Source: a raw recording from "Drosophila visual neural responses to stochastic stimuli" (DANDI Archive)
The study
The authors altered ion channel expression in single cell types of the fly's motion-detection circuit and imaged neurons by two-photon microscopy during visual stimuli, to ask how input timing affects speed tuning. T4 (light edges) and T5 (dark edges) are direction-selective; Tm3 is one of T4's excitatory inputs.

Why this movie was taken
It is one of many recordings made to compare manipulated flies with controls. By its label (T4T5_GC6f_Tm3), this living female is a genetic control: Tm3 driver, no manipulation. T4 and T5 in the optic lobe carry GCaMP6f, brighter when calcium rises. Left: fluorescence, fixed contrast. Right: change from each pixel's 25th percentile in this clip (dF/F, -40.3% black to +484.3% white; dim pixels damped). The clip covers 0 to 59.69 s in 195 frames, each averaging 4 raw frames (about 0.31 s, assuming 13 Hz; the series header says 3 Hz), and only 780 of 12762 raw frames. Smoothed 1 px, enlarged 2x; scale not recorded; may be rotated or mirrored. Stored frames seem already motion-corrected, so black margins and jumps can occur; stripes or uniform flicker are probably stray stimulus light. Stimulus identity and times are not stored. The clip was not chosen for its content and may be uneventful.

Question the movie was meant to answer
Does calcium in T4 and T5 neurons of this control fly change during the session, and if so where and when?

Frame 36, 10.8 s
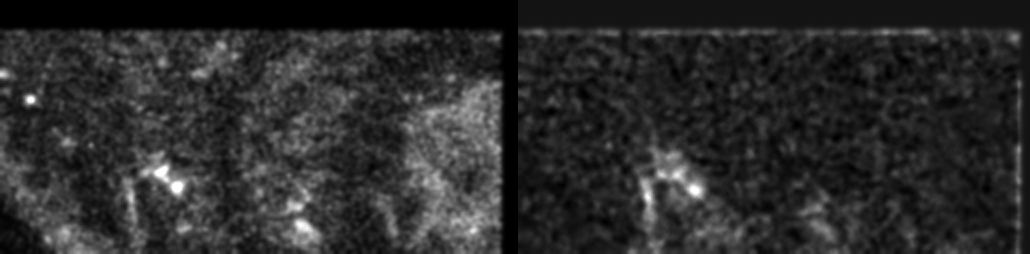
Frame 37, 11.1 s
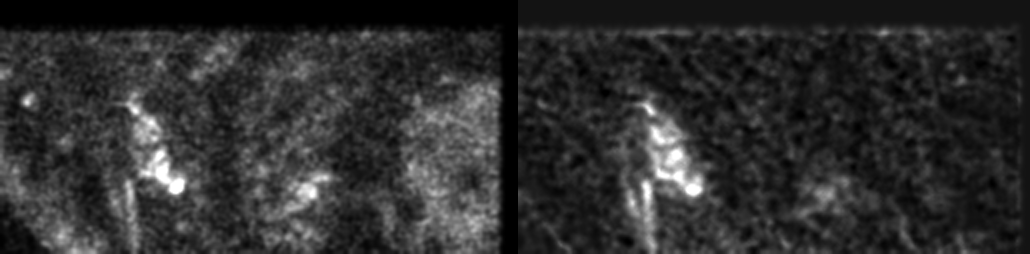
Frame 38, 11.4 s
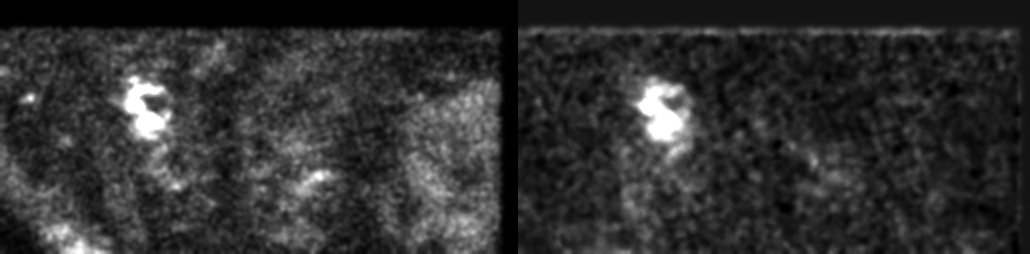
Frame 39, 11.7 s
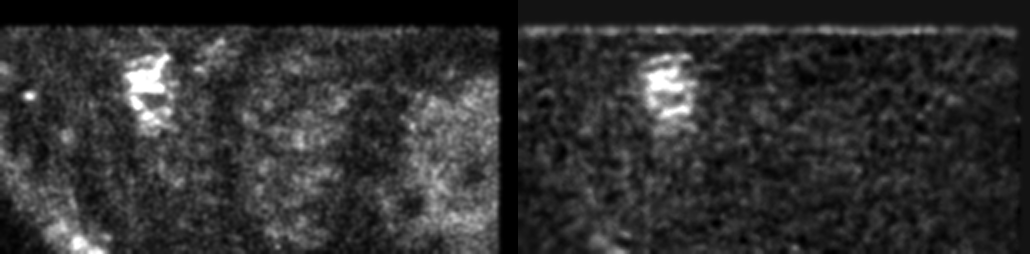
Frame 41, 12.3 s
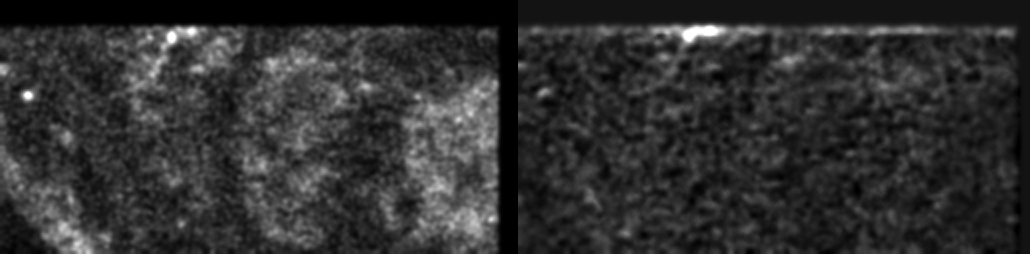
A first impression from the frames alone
Thin neurites respond to light sweeps of both directions, and their recruitment order reverses with direction. Seen: the process closest to the strips is active at 10.8 s and its parallel neighbour nearer the band joins at 11.1 s, repeated at 58.8 and 59.1 s. In the opposite sweep the order runs the other way: the neurite at the band end at 34.8-35.1 s, the middle process at 35.1 s, then the process closest to the strips, still bright at 35.7 s after the swellings have faded. The last process overlies its 10.8 s position within a few pixels. The terminals it seems to join at 10.8 s are quiet at 35.7 s, so it is unlikely to be one direction-selective axon feeding only that outer strip. Inference: each line is a columnar bundle of T4 axons of several subtypes, not yet separated into layers, and the lines form a retinotopic series. The notes called the 35.7 s event late activity of one neurite; this explains why it is late. Null-direction calcium in one axon is the main rival.

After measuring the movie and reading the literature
Motion-cell fibres light up in map order
In one fly, two thin nerve fibre lines leading to the motion-map layers brightened in one order in two activity waves and in the opposite order in the single wave that ran back, as expected if each visible line is several fibres lying in the order of the visual map.

Limits first. The reversed order is seen in one of six flies opened and in the only B wave of this clip. No single fibre is resolved, stimulus times are not stored, and full-rate data were unavailable. Direction and light/dark labels are inferred.

T4 cells detect moving light edges; their dendrites lie in the medulla, their terminals in the lobula plate layers, and both axons and cell-body fibres cross the second optic chiasm (PMC6797552). Two opposite waves cross the strips: A climbs the outer strips (frames 34-41, repeated 190-195) and B descends the inner two (111-119).

What is seen: three thin lines respond to both waves, the band-end line only weakly in A (z about 3.6). The line nearest the strips leads its neighbour by 0.75 and 0.64 frame in the two A waves and lags it by 1.01 in B; none of the 95% intervals includes zero. The band-end line comes last in A1 and first in B, but is uncertain in A2. The strip-side line keeps its place to about half a raw pixel. The 35.7 s event falls in step with the fading B wave rather than lingering after it. Lags are shorter than or about one averaged frame; averaging blurs them but would not invert them. Focus and motion checks found nothing that explains it.

What is inferred: the lines stay silent in both sweeps assigned to dark edges, pointing to T4. In B the line reaches 0.58 of its A response against 0.15 in the layer-1 swellings beside it. Several T4 fibres merged in one optical line explain this simply, about 65%; null-direction calcium in one axon, about 15%, predicts the same balance and is not excluded. In another control fly, two neighbouring lines prefer opposite waves, as unmerged fibres would.

Against: the SloRNAi fly reverses for one pair of lines, while two other lines do not fit; two of its four lines are no less direction-biased than one layer-1 patch (0.40 and 0.45 against 0.43). Two other flies show no thin lines, and one only faint ones. Layer 1 itself answers B weakly in all three flies measured. EM reports fibres of neighbouring T4 cells running bundles apart, so 'columnar bundle of T4 axons' is too strong; cell-body fibres may contribute.

Reversal is what any topographic fibre array would give. The nearest paper opened, PMC6797552, already has the anatomy; what is left is a functional glimpse in one fly. The source paper could not be opened.

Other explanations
1. Null-direction calcium in one axon or subtype, attenuated at the terminal (~15%). For: ridges overlap within ~0.5 raw px; layer 1 has an above-noise B signal (0.15-0.34 here; 0.17-0.43 in two other flies). Against: 0.58 vs 0.15 needs strong attenuation; opposite-preference neighbours in another fly. Not excluded. 
2. Cell-body fibres instead of, or with, axons (~50% that they contribute; compatible with the best reading). For: each T4 sends both through the chiasm and cell-body fibres cross all lobula plate strata, which could also give the weak B signal in layer 1. No test here. 
3. Order without a map (chance ordering of a few fibres) (~15%). For: one pair, one B wave, and lines R and S do not fit in rec_15983099. Against: the A order repeats, and L68 fits the series in A1 and B. 
4. Out-of-focus light from strips or band (<3%). Against: thin ridges, gap tracks, silence in dark sweeps. L68 in A overlaps the band and is the weakest point. 
5. Motion, registration or focus shift (<3%). Against: shifts of a few px, no signal in gap tracks, frames 36/37/114-117 correlate normally with quiet frames.

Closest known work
Nearest: PMC6797552 (opened), EM of the second optic chiasm. Same: T4 axons and cell-body fibres from several columns in bundles, largely topographic, uncrossed between medulla and lobula plate. Differs: anatomy only, and stresses loose fasciculation. Left as new: a functional glimpse, in one fly, of fibre order following a moving stimulus. 
PMC5582866 (opened), calcium imaging of T4/T5 in the four lobula plate layers. Same: layer-specific preferred directions, strong selectivity. Differs: lobula plate regions; no chiasm fibres in the passages read. 
PMC5047565 (opened), T4/T5 terminals with diagonal gratings. Same: layer direction map; suggests retinotopy. Differs: terminals only. 
PMC13211874 (opened), T4/T5 terminal regions chosen by contrast and direction response to edges. Differs: terminals only.

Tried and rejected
Motion or focus artefact: rejected by registration, gap tracks, quiet frames and the focus proxy. Bleed from strips: rejected by silence in dark sweeps. Late or lingering activity at 35.7 s: rejected; L130 rises z 3.7, 7.0, 10.3 over frames 115-117, falls to 3.1 at 118 and is gone at 119, while the layer-2 centroid moves down (y 158, 179, 185, 194 at 115-118) and weak low layer-2 signal centres at 117.15, so it is in step with wave B. Separating A and B fibres inside L130: inconclusive. General reversal in rec_15983099: failed, 1 pair of 4 lines. Line-versus-layer balance in other flies: supports in 2 of 4 lines of rec_15983099. 
Processing: each frame averages 4 raw frames, which hides sub-0.31 s order and could blur lags but would not invert them between waves; the 1 px smoothing and single plane can merge separate fibres into one line, which is the preferred reading; the excerpt is 780 of 12762 raw frames and holds only one B wave.

